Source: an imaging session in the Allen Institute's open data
# Strong patterns quiet most interneurons in upper visual cortex, and repetition partly releases them

Cortical neurons usually respond more to a stronger stimulus and less to a repeated one. Most of the inhibitory neurons in this patch of mouse primary visual cortex did the reverse on both counts. Of 467 interneurons, 85% were more active during a barely visible grating than during a bold one. When a bold grating had the same orientation as the one before it, 77% were more active than after a change of orientation. In one small group, repetition brought the rise in activity forward by almost a second.

One idea could explain both reversals. A strong pattern may recruit a suppressive influence that holds most interneurons down, and that influence may tire separately for each orientation. The reversals are measurements from one session in one mouse. The tiring suppression is an interpretation, and its source remains unidentified.

## The circuit and the experiment

Cortical interneurons inhibit one another as well as excitatory cells. Parvalbumin (PV) cells mainly inhibit cell bodies. Somatostatin (SST) cells inhibit dendrites and other interneurons. Cells containing vasoactive intestinal peptide (VIP) inhibit SST cells and are inhibited in return. The upper layers also hold Lamp5 cells, which dominate layer 1, and the rarer Sncg cells. Earlier work found that VIP cells prefer low contrast and SST cells high contrast, with the balance tipping near 20% contrast (Millman and colleagues, eLife, 2020).

Here inhibitory neurons of all classes carried the calcium indicator jGCaMP8s, so the classes can be seen working together, although no cell's molecular identity is known. Eight planes, each 400 µm wide, were imaged about 9.5 times a second at depths of 38 to 321 µm, roughly layer 1 to the bottom of layer 2/3. The 467 cells are those with a clear signal, after removing likely duplicates.

The mouse, a five-month-old male, had no task. It watched 1,094 drifting gratings in eight directions, each lasting 2 s with a 1 s gap. One block varied contrast from 5% to 80% at a drift rate of 1 cycle per second (1 Hz). Another varied drift rate from 1 to 15 Hz at 80% contrast. Both were repeated after six minutes of grey screen. The mouse ran for 83% of the session, typically at 28 cm/s, so this is mostly a portrait of cortex during locomotion.

The logged stimulus times were 20 s early and were corrected. Stimulus labels were reconstructed from the protocol and checked against the responses. Unless stated otherwise, a response is the change in fractional fluorescence (ΔF/F) from just before a grating to its final second.

## One large group and three small ones

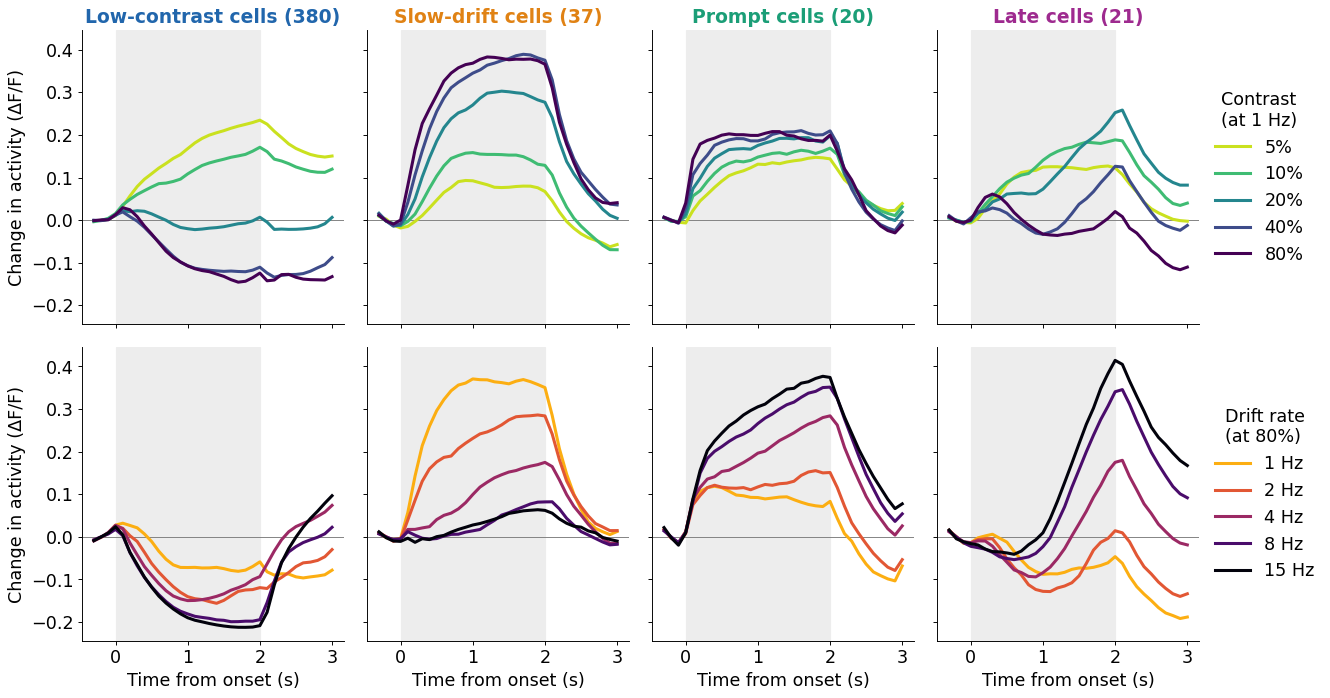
The figure shows the average responses of four groups of cells, with the grating period shaded. The first finding is how far the preference for faint patterns extends. During a grating of 5% contrast, activity rose significantly in 91% of all interneurons. At 80% contrast, only 19% rose and 69% fell. At 15 Hz, 78% fell.

The largest group, here called low-contrast cells, held 380 neurons, or 81% of the total. Their response was +0.21 at 5% contrast, about zero at 20%, and −0.13 at 80%. Part of the rise at 5% was recovery from earlier gratings, but it still exceeded the rise during 12 omitted gratings by about 0.12.

Movement does not explain this preference. It was significant in 84% of cells during uninterrupted running, and in 74% on the few trials when the mouse stood still. Fast gratings did slow the mouse, from 26 to 19 cm/s, but suppression was just as deep on trials without slowing. Nor is the preference stray light from the surrounding mesh of fibres, the neuropil. That mesh also preferred low contrast, but 83% of cells kept their preference when its signal was subtracted in full.

The tuning resembles that of VIP cells, yet VIP cells are a minority of interneurons, so other classes probably take part. In another study, gratings suppressed Sncg cells and some Lamp5 and VIP cells, but mostly excited interneurons, including almost all responsive PV and SST cells (Bugeon and colleagues, Nature, 2022). Suppression of a large majority is therefore unexpected. That study used half-second gratings of limited size. The longer and presumably larger gratings here may have engaged surround suppression, in which a wide pattern reduces local excitation. Interneurons that follow their excitatory neighbours would then fall with them.

The second finding is that the cells excited by strong gratings divide by drift rate and timing. Thirty-seven slow-drift cells (8%) grew more active with contrast, from +0.08 at 5% to +0.38 at 80%, levelling off by 40%. They needed slow motion: at 15 Hz their response was only +0.05. Their contrast tuning fits SST cells, though that identity is a guess.

Another 41 cells (9%) were excited by fast drift and preferred it. Twenty prompt cells reached half their peak in a median of 0.3 s. Twenty-one late cells took 1.5 s and were typically still climbing when the grating ended. No cell fell between 0.7 and 1.0 s, and each cell's delay was consistent across the two halves of the session (correlation 0.88). The late climb occurred whether the mouse sped up or slowed down, but was largely lost on 25 trials when it stood still. A half-second stimulus would have missed it almost entirely.

These preferences were stable. Sorted separately in each half of the session as low-contrast, slow-drift, fast-drift or none of these, 94% of cells received the same label, against 67% by chance. Nine cells fitted no group overall.

## What one grating leaves for the next

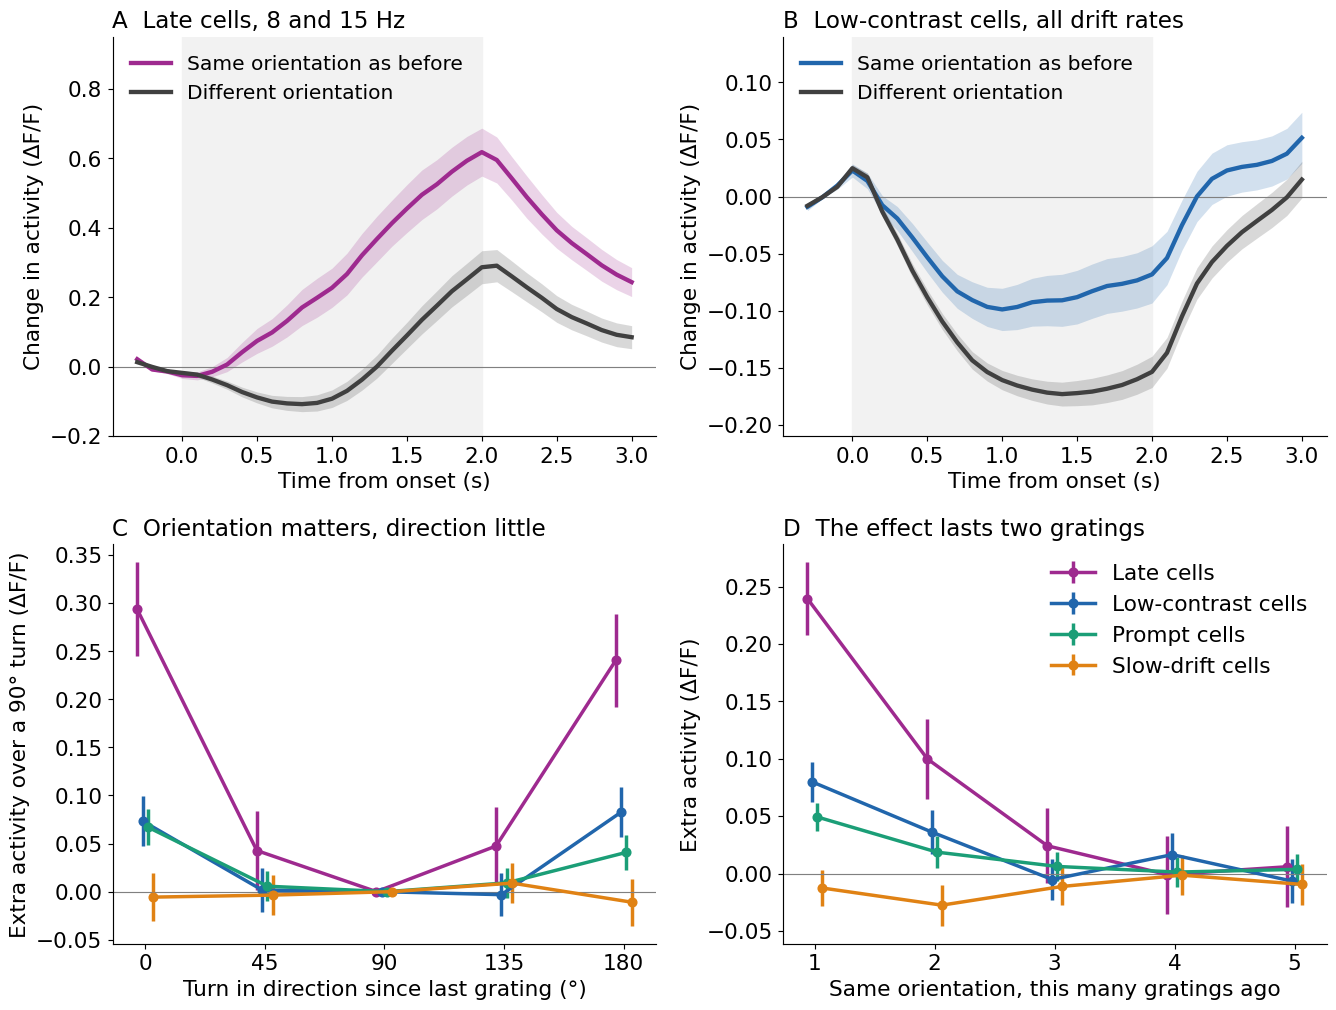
The third finding is the most distinctive: interneurons were more active when an orientation repeated than when it changed. In the drift-rate blocks, 144 gratings shared the orientation of their predecessor and 389 did not. Allowing for the current stimulus, the previous drift rate and running, 361 cells were significantly more active on repeats. Only 14 were less active, and all 14 were slow-drift cells.

Late cells changed most, and every one of them showed the effect (panel A; bands and bars are 95% confidence intervals). When a fast grating brought a different orientation, they first dipped, and needed 1.5 s to climb 0.1 above their starting level. When the orientation repeated, the dip vanished and they reached that level in 0.6 s, though they still needed 1.2 s to reach half of their higher peak. Their response grew from 0.09 to 0.44. Recent input can therefore shorten the delay, which cannot simply reflect a slow cell or a slow indicator.

In low-contrast cells, repetition halved the suppression, from −0.17 to −0.09 (panel B). Prompt cells gained about 0.05.

The circuit remembered the tilt of the stripes and little about their motion (panel C). A grating moving in the opposite direction worked almost as well as one moving the same way. A turn of just 45° abolished the benefit in low-contrast cells and removed about 85% of it in late cells. In low-contrast cells, the benefit was equally large whether the drift rate stayed the same or changed fourfold or more.

The memory also survived an intervening grating (panel D). An orientation seen two gratings earlier, which had ended 4 s before, retained 40–45% of its effect in late and low-contrast cells. By three gratings back, little was left.

Leftover calcium is an unlikely cause, because fluorescence just before the grating was the same on repeats and changes. The gain in low-contrast cells was 0.08 in each half of the session and persisted during uninterrupted running. It was more than twice the largest value obtained by shifting the trial sequence, and 319 cells still showed an increase after full neuropil subtraction. It appeared again in the separate contrast blocks when both gratings had at least 20% contrast (0.08), but was not detectable after a faint predecessor. Eye movements that follow the drift would reverse with its direction, so they are a poor explanation too.

The probable mechanism is adaptation of a suppressive pathway. In other work on visual cortex, adapting to large gratings can weaken surround suppression and so enhance responses (discussed by Gao and Liu, Frontiers in Computational Neuroscience, 2022). In mice, PV and VIP cells grow more responsive during a sustained grating while most SST cells fade (Heintz and colleagues, Nature Communications, 2022). On this reading, late cells receive excitation and suppression together and emerge as the suppression tires. A repeated orientation finds it already tired. The narrow tuning suggests that the fatigue lies in orientation-selective excitatory cells or their synapses. Gradually strengthening excitation, or extra suppression by a changed orientation, could also contribute.

The fourth finding is that fast gratings were followed by a near-universal rebound, while slow ones divided the population. After a 15 Hz grating, 94% of low-contrast cells rebounded, by a group average of 0.26 within a second (first figure, left column). The rebound grew with drift rate: 0.07 at 2 Hz, 0.15 at 4 Hz and 0.19 at 8 Hz. The mouse tended to speed up after fast gratings, but the rebound was just as large when it did not.

After a strong 1 Hz grating the average stayed flat, but only because two behaviours cancelled. About a third of low-contrast cells, which had been deeply suppressed, rebounded by 0.12. Nearly half, which had been only mildly suppressed, fell by a further 0.08. Cells behaved the same way in both halves of the session (correlation 0.97), so the large group probably contains more than one kind of cell. A guess is that the first kind is released from inhibition when the grating ends, while the second loses excitation that had partly offset it.

The contrast of a slow grating carried over into later trials. Higher contrast lowered the group's fluorescence during the next grating by 58% of its immediate effect, and during the one after by 28%. Slow calcium clearance may account for much of that, since in estimated firing the figures were only 16% and 11%.

## Depth matters more than sideways distance

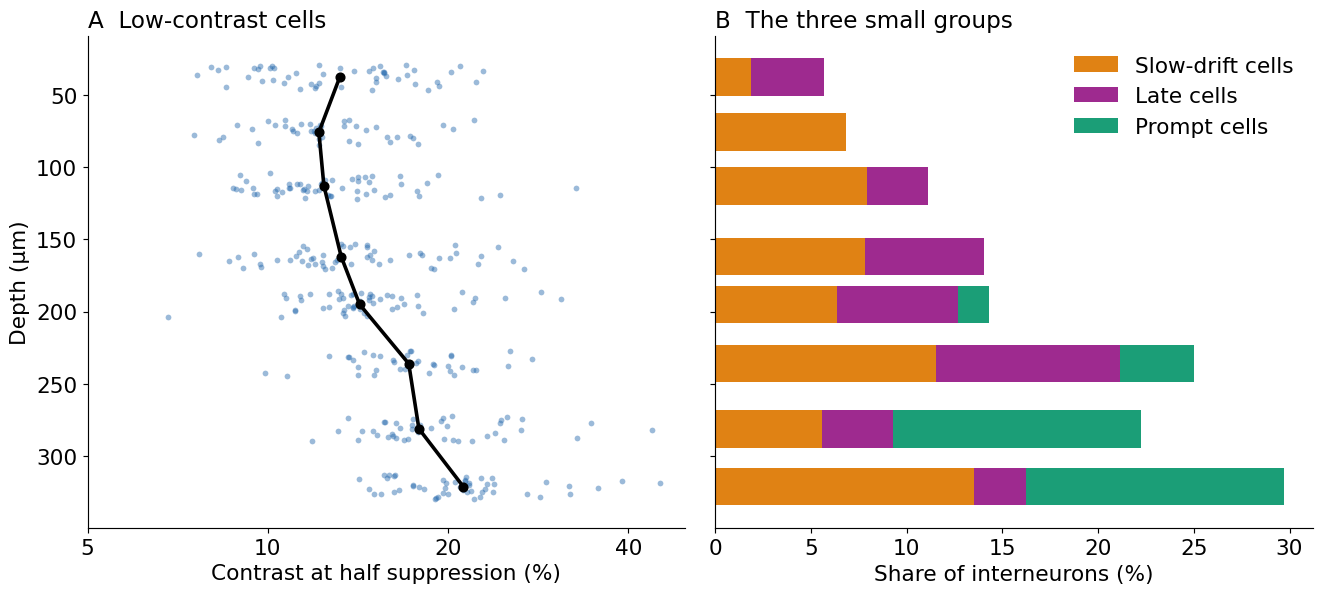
The fifth finding is a gradient with depth. Low-contrast cells near the surface were suppressed by weaker patterns than deep ones (panel A, medians in black). The contrast that took a cell halfway from its activity at 5% to its activity at 80% was 12–13% in the upper four planes. It rose to 17% at 236 µm and 21% at 321 µm (rank correlation with depth, 0.54). The gradient held in both halves of the session, in estimated firing, and among the brightest cells. A 20% grating thus suppressed the shallow cells while leaving the deepest about as active as an omitted grating did.

The mix of cells changed too (panel B). The three small groups together made up 6% of interneurons in the top plane and 30% in the bottom one. Nineteen of the 20 prompt cells lay at 236 µm or deeper, where only 39% of all cells were found. Late cells were spread across depths.

Deep cells lie closer to the input arriving from the thalamus and layer 4, which could both speed their responses and offset suppression. Millman and colleagues found a related trend in excitatory cells, whose preference shifted towards high contrast in deeper layers. A changing mixture of interneuron classes could produce the same gradient.

The sixth finding is that low-contrast cells shared their fluctuations widely across the cortical surface. After accounting for stimuli and running, the activity of pairs at similar depths varied together from trial to trial with a correlation of 0.45 when within 50 µm. The correlation was still 0.36 beyond 300 µm. Slow-drift cells fluctuated with each other (0.26) but, pair by pair, hardly with the low-contrast cells (−0.05). None of the three small groups formed a detectable cluster.

Low-contrast cells also shared a direction bias. Strong, slow gratings suppressed them less along one axis of motion, nominally horizontal, than in other directions (−0.04 against −0.13). The mouse ran faster during those gratings (31 against 24 cm/s), but the bias remained after allowing for speed. That axis held the best direction of 73% of these cells, although shared fluctuations alone would typically gather about half on one axis. Slow-drift cells instead had individual preferences, unrelated even between neighbours. Direction tuning was stable between session halves in both groups, with median correlations of 0.72 and 0.89. Broad pooling of common input would explain what the majority share, although unmeasured arousal could add to their fluctuations. The strong front-to-back preference reported for VIP cells did not appear: at low contrast the nominally opposite direction was at least as effective. That comparison depends on the reconstructed direction labels.

## The blank screen and the first minute

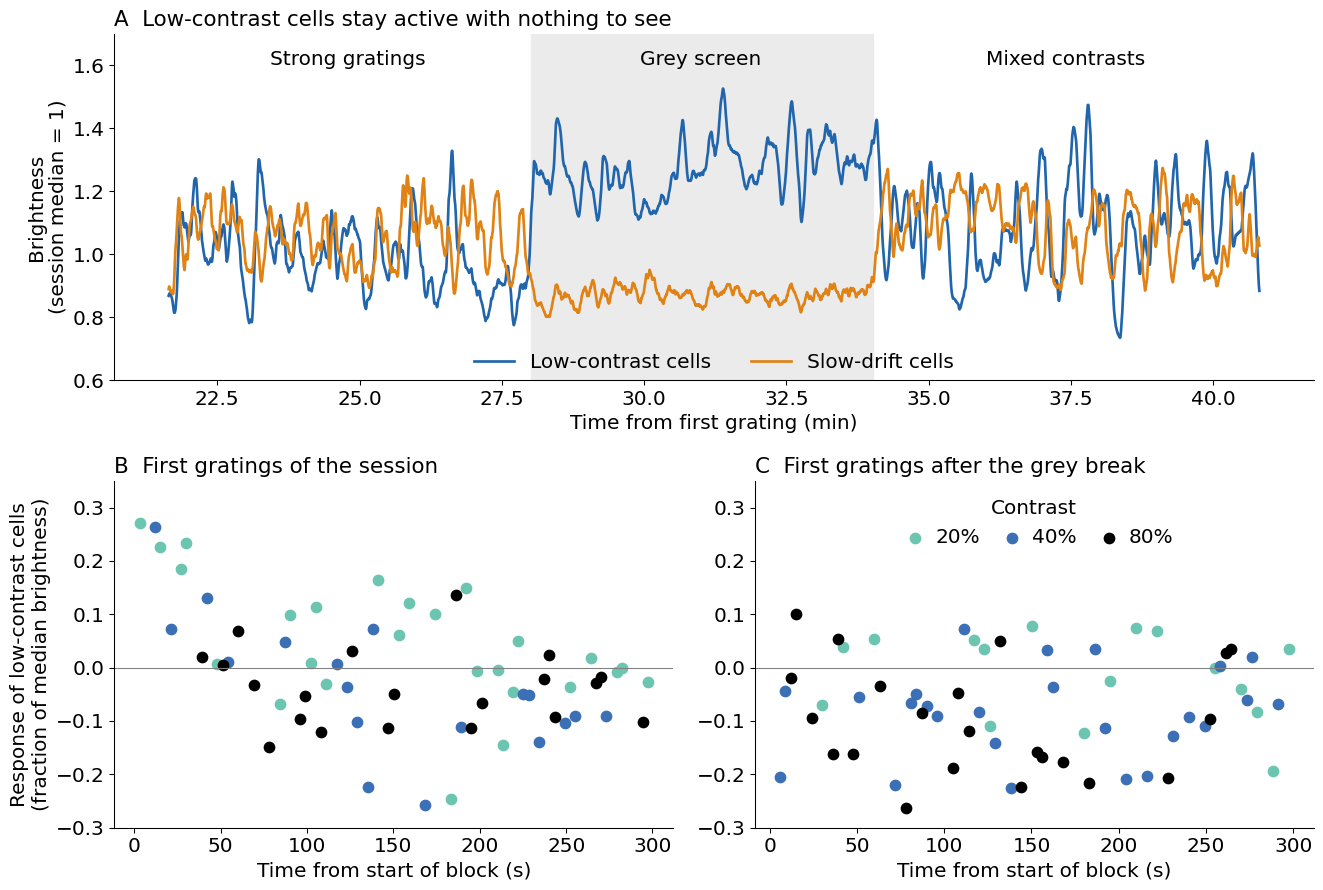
Low-contrast cells did not need a stimulus to be active (panel A). During the grey break, the typical cell was 21% brighter than in the surrounding minutes of gratings, while slow-drift cells were 20% dimmer. The mouse ran less during the break, and the low-contrast cells stayed active even when it stopped (ΔF/F of 0.47 when still and 0.58 when running). Even a 5% grating lifted their fluorescence only to about its level on grey. They appear to have a standing drive that strong patterns interrupt.

The seventh finding is that this interruption was missing when the session began (panel B). The eight gratings of at least 20% contrast in the first 45 s raised the low-contrast cells' brightness by 18% on average, though the only one at 80% barely changed it. The same stimuli later lowered it by 4%. The share of these cells with a positive response fell from 87% to 31%, although running speed was similar (26 and 24 cm/s). With stimulus and running taken into account, no later run of eight such gratings showed even half this excess.

Six minutes of grey did not restore the early excitation (panel C), so it differs from the orientation memory, which faded in seconds. VIP cells are known to be driven by novel images and suppressed by familiar ones (Garrett and colleagues, eLife, 2020). A burst of novelty or arousal might similarly have lifted most interneurons here. This is the most tentative finding, because it was a single episode, noticed after the fact, with no pupil measurement available.

## Who does the suppressing?

The obvious candidates are the slow-drift cells, acting as SST cells that inhibit everyone else. At 1 Hz the evidence fits. They rose with contrast as the majority fell, and they were quiet on grey. Repeating an orientation at 1 Hz reduced their response by 0.05 while releasing the majority. During strong, slow gratings the two groups' averages also moved in opposition from trial to trial (correlation −0.3), though this does not show which inhibits which. In the first 45 s, when suppression was absent, slow-drift cells gave about 80% of their usual response in fluorescence and about half in estimated firing.

They cannot be the whole answer, because as a group they barely responded at 15 Hz, when suppression was deepest. Prompt cells are unlikely to fill the gap, because repetition made them more active just as suppression weakened.

Fast gratings therefore probably act by some other route, perhaps through inhibitory cells below the imaged depth or through a withdrawal of excitation. No excitatory cells were recorded, so these possibilities remain open. What this session shows is that most upper-layer interneurons in a running mouse can fall quiet as the stimulus gets stronger, and that how far they fall depends on which orientations were seen in the last few seconds.

